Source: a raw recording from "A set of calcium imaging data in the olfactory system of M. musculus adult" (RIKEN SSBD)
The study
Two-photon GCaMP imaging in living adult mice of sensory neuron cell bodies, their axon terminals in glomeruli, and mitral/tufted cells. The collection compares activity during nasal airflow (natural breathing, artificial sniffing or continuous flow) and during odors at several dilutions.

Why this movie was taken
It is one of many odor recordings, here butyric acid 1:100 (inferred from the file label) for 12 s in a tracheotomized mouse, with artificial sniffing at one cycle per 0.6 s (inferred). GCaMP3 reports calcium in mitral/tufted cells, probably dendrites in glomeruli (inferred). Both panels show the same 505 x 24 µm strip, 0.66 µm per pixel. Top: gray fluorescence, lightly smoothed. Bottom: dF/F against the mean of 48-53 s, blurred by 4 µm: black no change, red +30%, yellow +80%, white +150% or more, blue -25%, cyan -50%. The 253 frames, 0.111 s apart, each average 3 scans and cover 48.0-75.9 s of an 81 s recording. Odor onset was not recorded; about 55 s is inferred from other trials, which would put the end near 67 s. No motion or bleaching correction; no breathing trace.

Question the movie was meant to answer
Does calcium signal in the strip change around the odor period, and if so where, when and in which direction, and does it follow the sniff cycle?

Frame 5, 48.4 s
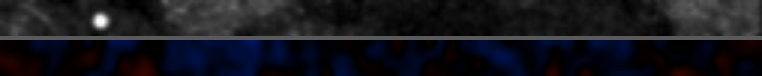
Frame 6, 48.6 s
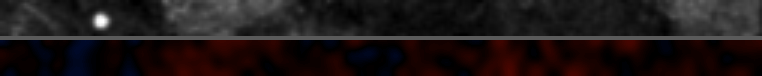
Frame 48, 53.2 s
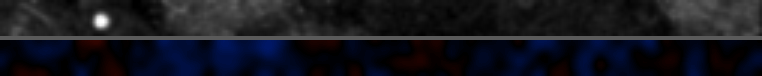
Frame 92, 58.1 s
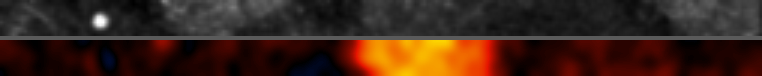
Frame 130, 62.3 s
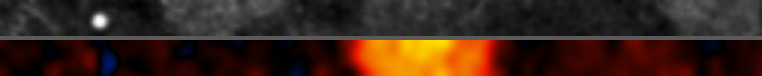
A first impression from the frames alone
The responder doubles its pulse from first to second odor sniff, while the larger tuft is nearly full size at once. The mitral/tufted dendrites of the responder reach only about +32% on the first odor sniff and +64% on the next, and then hold. The kymograph shows one weaker pulse followed by a uniform train. The larger tuft is already near +25-29% on that first sniff. Odor build-up alone should scale both glomeruli, unless their concentration curves differ, so facilitation of the input or a less sensitive receptor is the better guess. GCaMP3 summation contributes, because the second pulse starts from a raised level, but the steps after the second are much smaller. Notes report the same step in three other trials.

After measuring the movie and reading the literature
Butyric acid response peak doubles by second sniff
In four of four trials of one imaging field, one glomerulus's calcium peak about doubled from the first to the second sniff of butyric acid while its neighbour was near full size at once, but leftover calcium and the steep sensitivity of the GCaMP3 sensor can account for most or all of the doubling.

When butyric acid arrives, one glomerulus in the strip responds strongly and in step with the 0.6 s artificial sniff. In four of four trials of this field its calcium peak is 31-33% on the first odor sniff and 60-67% on the second, against pre-odor noise of 1.0-1.2%. The neighbouring tuft is at or close to its largest peak on the first sniff (28-51%) and then declines, although in the main movie it still rises from 28 to 32%. Motion, clipping, repeated frames and frame averaging do not explain this.

'Doubles its pulse' needs correcting. The second pulse starts from 17-20% of signal left by the first. From its own trough it is 1.19-1.47 times the first, and later pulses are 0.86-0.98 of it. The peak doubles in four of four trials; the pulse doubles in none.

Is the extra size neural? If GCaMP3 reported calcium linearly, yes: deconvolution gives a second input 1.54-1.85 times the first, and two equal inputs fit badly. But a published titration gives GCaMP3 a Hill coefficient of 3.2 and Kd of 330 nM. With those values the ratio is 1.12, 1.25, 1.03 and 1.11, and forcing the first two inputs equal barely worsens the fit. A gentler sensor, Hill 2.1, leaves 1.20-1.44, and trial 6 stays above 1 in every model. Resting calcium and dynamic range were assumed, the inversion is static, and the detector offset is unsubtracted. The first reader's own test, equal increments after deconvolution, therefore depends on the sensor curve. With the published curve, later inputs must also weaken (0.67-0.76 of the first).

The contrast between the two glomeruli is firmer: the responder's input ratio exceeds the tuft's in four of four trials under all four sensor models. The tuft fits are poor, its airflow rhythm was not removed, and this is one pair in one field. A partial concentration on sniff one, read by receptors of different sensitivity, could produce it; with no odor trace and one dilution, that cannot be tested. The on-phase first upstroke argues against a late first sniff but says nothing about concentration.

The record carries no paper text and the source was not found. Glomerulus-specific facilitation and adaptation across successive inhalations is already reported (PMC8059884), as are first-versus-second-inhalation comparisons (PMC8578712). What remains is a reproducible example of a known kind whose cause these movies cannot decide.

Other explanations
1. Genuine facilitation of input or mitral/tufted drive over sniffs 1-2 (about 20% as main cause). For: linear and Hill 2.1 deconvolution (1.54-1.85, 1.20-1.44); facilitating glomerular glutamate is published. Against: near 1 in 3 of 4 trials with published GCaMP3 values (1.03-1.12; 1.25 in trial 6). The decisive recording is missing.

2. Odor reaches only part of its final concentration on sniff 1, and the two glomeruli have different dose-response curves (about 20%). For: it fits a small first response in a less sensitive glomerulus and an early full one in a sensitive glomerulus. Against: nothing measured here excludes it; the responder's decay without a clear further pulse after the last peak is weak evidence of fast wash-out only.

3. First sniff only partly filled with odor (about 5%). Against: upstroke on phase and similar rise time. Valve timing is unknown.

4. Motion, clipping, repeated frames or frame averaging (under 2%). Against: checks.

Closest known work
PMC8059884 (Moran et al. 2021), nearest, opened in passages: successive inhalations of one odorant cause facilitating, adapting or suppressive glutamate signals that differ between glomeruli under the same odor and match mitral/tufted calcium; the discussion names rising concentration at the epithelium, adaptation and external tufted cell entrainment as possible causes. Same: different per-sniff trajectories in glomeruli given one odor. Differs: its index compares beginning and end of the presentation. Left as new: only this butyric acid example and its two-sniff timing in one field.

PMC8578712, opened in passages: first and second inhalation responses under GABA-B and glutamate blockers; blocking multisynaptic excitation reduces adaptation or enhances facilitation. Same: first-versus-second-inhalation glomerular imaging. Differs: pharmacology.

PMC3610170, opened in passages: sums a fixed sniff-triggered response to predict anesthetized signals and plots amplitude against sniff number, with habituation. Same: summation model. Differs: no first-to-second step in the passages read.

PMC4630588, opened in passages: GCaMP3 Hill 3.2 and Kd 330 nM in vitro, the basis of the sensor account.

PMC6397952, not opened (abstract): mitral/tufted coding of concentration change across inhalations.

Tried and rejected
Gray-panel dF/F gave 200-500%, probably because the display black level is subtracted; not used for amplitudes. A coarse-grid deconvolution hit grid limits; its tuft input ratios (0.63-0.79) are replaced by continuous fits (1.04, 0.73, 0.75, 0.76), which remain poor for the tuft (rms 4.3-6.3%). A power-law fit printed nothing and was dropped. Motion, clipping, duplicate frames, frame averaging and a late first pulse were tested and rejected. The flank right of the responder rises only 1.1-1.4 in peak from sniff 1 to 2, so the doubling is not general, but that signal is weak and airflow-modulated.

